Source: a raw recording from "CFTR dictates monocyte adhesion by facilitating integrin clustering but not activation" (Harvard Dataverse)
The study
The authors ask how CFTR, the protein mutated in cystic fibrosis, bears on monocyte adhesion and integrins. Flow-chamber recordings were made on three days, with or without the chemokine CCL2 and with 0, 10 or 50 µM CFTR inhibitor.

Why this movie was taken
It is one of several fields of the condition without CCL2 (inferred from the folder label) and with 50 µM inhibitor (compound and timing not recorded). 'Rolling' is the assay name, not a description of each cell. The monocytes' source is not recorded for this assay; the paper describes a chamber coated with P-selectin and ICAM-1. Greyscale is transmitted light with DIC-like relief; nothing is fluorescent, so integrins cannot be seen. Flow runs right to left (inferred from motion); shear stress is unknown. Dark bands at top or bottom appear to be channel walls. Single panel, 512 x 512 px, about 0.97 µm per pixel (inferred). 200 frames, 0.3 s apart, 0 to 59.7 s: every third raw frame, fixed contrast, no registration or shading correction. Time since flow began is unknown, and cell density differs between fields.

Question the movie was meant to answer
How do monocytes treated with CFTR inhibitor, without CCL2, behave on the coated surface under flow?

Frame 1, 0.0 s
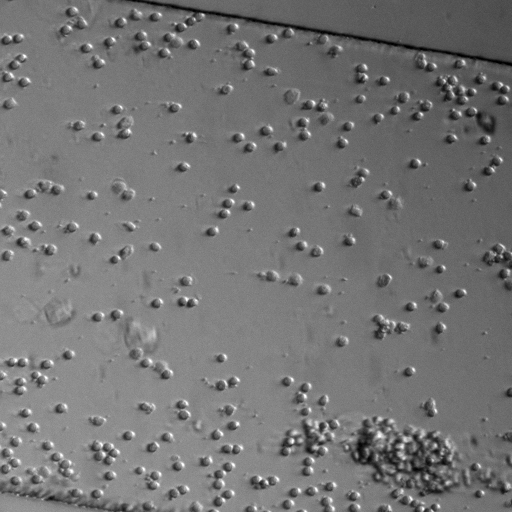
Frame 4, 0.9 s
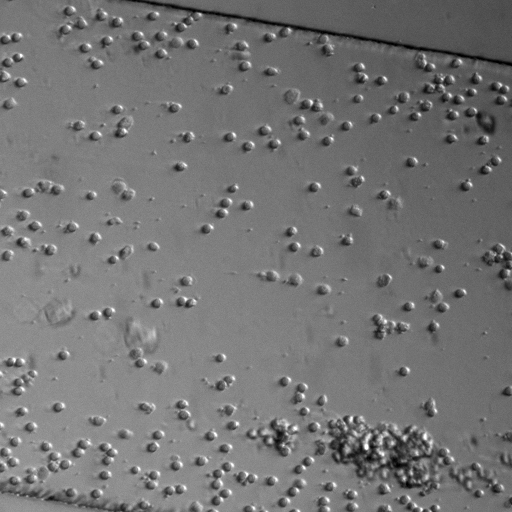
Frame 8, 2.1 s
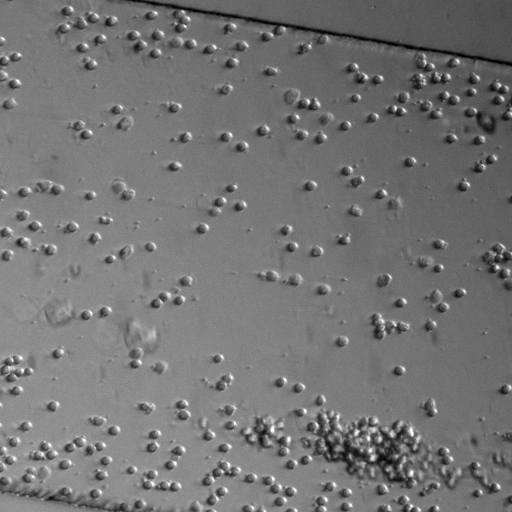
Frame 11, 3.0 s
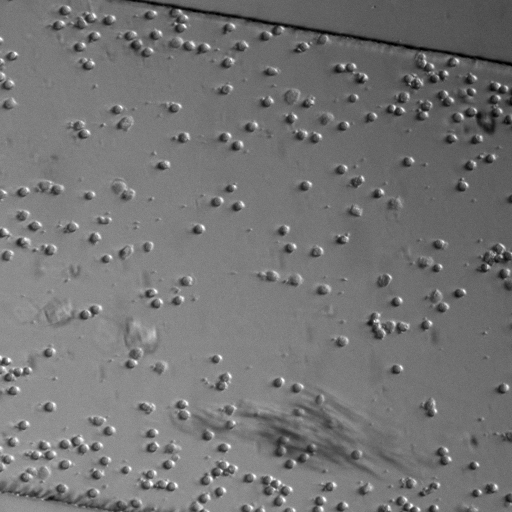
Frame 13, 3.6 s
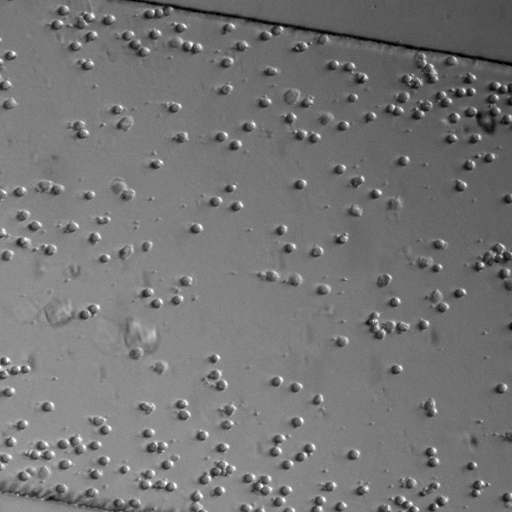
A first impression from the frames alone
Rolling and held monocytes behave as two populations that do not exchange within a minute. Seen: about eleven held cells in the close-up, some grainy and some round, are there at 0.0 s and still there at 59.7 s. No roller crossing this region becomes lastingly fixed, including those that press against held cells. Across the field my counts give about 70 fixed cells throughout while rollers fall. Established: rolling usually precedes integrin-dependent arrest, so some conversion would be expected if arrest were continuing. Inference: holding was settled before recording, by early integrin activation, a pre-activated subset, damage or nonspecific sticking, and rolling on P-selectin for up to a minute rarely converts a cell here. Inhibitor treatment cannot be named as the cause.

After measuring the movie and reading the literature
Rolling monocytes rarely stop, but stuck ones leave
In this one-minute movie without the chemokine CCL2, one rolling white blood cell was seen to come to a lasting stop, while about seven of some 68 stuck cells or pairs let go, so the two groups do exchange, mostly in one direction.

Monocytes roll on P-selectin and normally stop when a chemokine such as CCL2 switches on their beta2 integrins. The first reader proposed that rolling and held cells here do not exchange within a minute. What would settle the cause cannot be run: no CCL2 movie without inhibitor, no onset of flow, no viability or integrin stain. I could only count exchange.

In the close-up the reader is right: 18 objects stay put and 0 of 27 roller fragments become lastingly fixed. That is only about ten roller-minutes, too few to show that arrest is absent. Speeds are strongly split, the stage is still and no frames repeat.

Across the field, exchange happens. Seven release events occur, six visible in raw frames, while 61 cells persist. One cell creeps and then moves on along the surface; others vanish within a frame or two. Held cells fall from 87 to 71. In the other direction, one roller slows and stays at (501,415) for the last 20 s, a rate of 1.2 per 100 roller-minutes with a range of 0.0-6.5.

The same tracker checks arrests in the two CCL2 fields, or 74 and 14 per 100 roller-minutes. In sister field 4 and the untreated field it called three each, all false by eye. Evidence against a clean rule comes from sister field 2: it has the same condition, about four or five real arrests in a crowded view, and gains held cells. Release counts show no dependable CCL2 contrast.

A first test suggested that rollers knock held cells loose, but it counted the leaving cell as its own neighbour. Corrected, one of seven releases here had contact; in the crowded untreated field seven of twelve did, against 2.8 expected. Bumping may matter there.

The best reading is ordinary: without chemokine, selectin rolling seldom becomes firm holding, and some held cells let go. The nearest opened paper, PMC13685610, already states that chemokine drives rolling to firm adhesion in monocytes; PMC3392659 and PMC5291781 cover the background. Only the counts are new. Why cells were held at the start is untested, and so is CCL2 as the cause, with one field per dose and unequal densities. The inhibitor is not implicated, since the one untreated field also shows hardly any arrest. The source paper could not be read. Sampling every third frame cannot create 12-s holds, but median filtering may count slow creepers as held, so I checked the named events in raw frames.

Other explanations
1. Two populations with no exchange at all (the reader's title). Against: 7 release events, 6 clear, and 1 arrest in the same minute. It holds only in the close-up, over about 10 roller-min. Likelihood 0.05 field-wide.

2. Held cells are a damaged or nonspecifically stuck subset. For: several are grainy and flat. Against: round held cells exist, and (302,153) moved on along the surface after release. Untested without a viability stain. Likelihood 0.3 for most of the persistent cells.

3. The inhibitor blocks arrest. Against: in the single untreated field, 0 of 3 called arrests were real, so low arrest does not need inhibitor. For: CCL2 with 50 uM arrests less than with 10 uM, but one field each and densities differ. As cause here 0.1.

4. Rollers bump held cells loose. The first test (6/8) was biased because it counted the leaving cell as its own neighbour. Corrected: 1/7 here (0.2 expected), 1/7 in NA50 field 4 (1.4 expected), 7/12 in the crowded untreated field (2.8 expected); pooled 9/26 against 4.5 expected, P about 0.007. So not supported as the main cause here, but not excluded in crowded fields.

5. Tracking failure hides arrests. Partly true: it breaks tracks and also makes false arrests. Against it as the whole explanation: 24 and 16 arrests called with CCL2 by the same tracker, and the independent held-site method gave 33 and 32 there against 2 here, 1 real.

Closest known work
Nearest opened: PMC13685610, which cites the source paper as ref 13. It states that leukocytes including monocytes first roll by PSGL-1 on P- or E-selectin and adhere firmly to ICAM-1 after chemokine stimulation (CCL2 for monocytes). Same: predicts rare arrest without CCL2. Left as new: only counts of transitions and releases for this dataset, not a new principle.

PMC3392659 (opened; neutrophil review): GPCR signals move rolling cells to arrest; E-selectin rolling can slow cells and arrest them if ICAM-1 is dense. Same: fits rare and occasional chemokine-free arrest. Differs: neutrophils, no rates for this assay.

PMC5291781 (opened): neutrophils firmly adhered on P-selectin without chemokine under flow. Same: chemokine-free held cells are known. Differs: neutrophils, calcium readout; no release counts in the passages read.

Search hits only, not opened: PMC3849276, PMC3656870.

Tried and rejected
- Energy-based detection picked up dust and walls; replaced by a matched template.
- Density-based held-site list: many 'new' and 'lost' sites were dust, wall texture or flicker; replaced by running medians with an emptiness test.
- Biased contact test, corrected in a check.
- (87,434) as an arrest: continuous creep.
- Program-called arrests in NA50 field 4 and the untreated field: 6 of 6 false by eye; at least 2 of 8 in NA50 field 2 are old held cells.
- Tracked 'held to roll' at (269,38) in this movie is a dust site, and the (236,92) track there is a mis-link; releases are taken from the strips instead.
- Release rates per held-min (9.3 here; 6.0, 14.5, 12.5 without CCL2; 4.8, 3.9 with CCL2) as a CCL2 effect: dropped, since some listed cells were not held from the start, and single-track held-to-roll counts at 18 s were 4, 4, 0 and 6 without CCL2 against 5 and 3 with it, no clear contrast.
- Inhibitor effect: not claimed.

COULD PROCESSING MAKE IT? Every third raw frame (0.3 s) hides stops under a second but not holds of 12 s. The 9-s medians can count slow creepers as held, so held totals are upper estimates; the named events were checked in raw frames. The 60-s excerpt cuts off both histories, so 'lasting' means to the end of the movie.

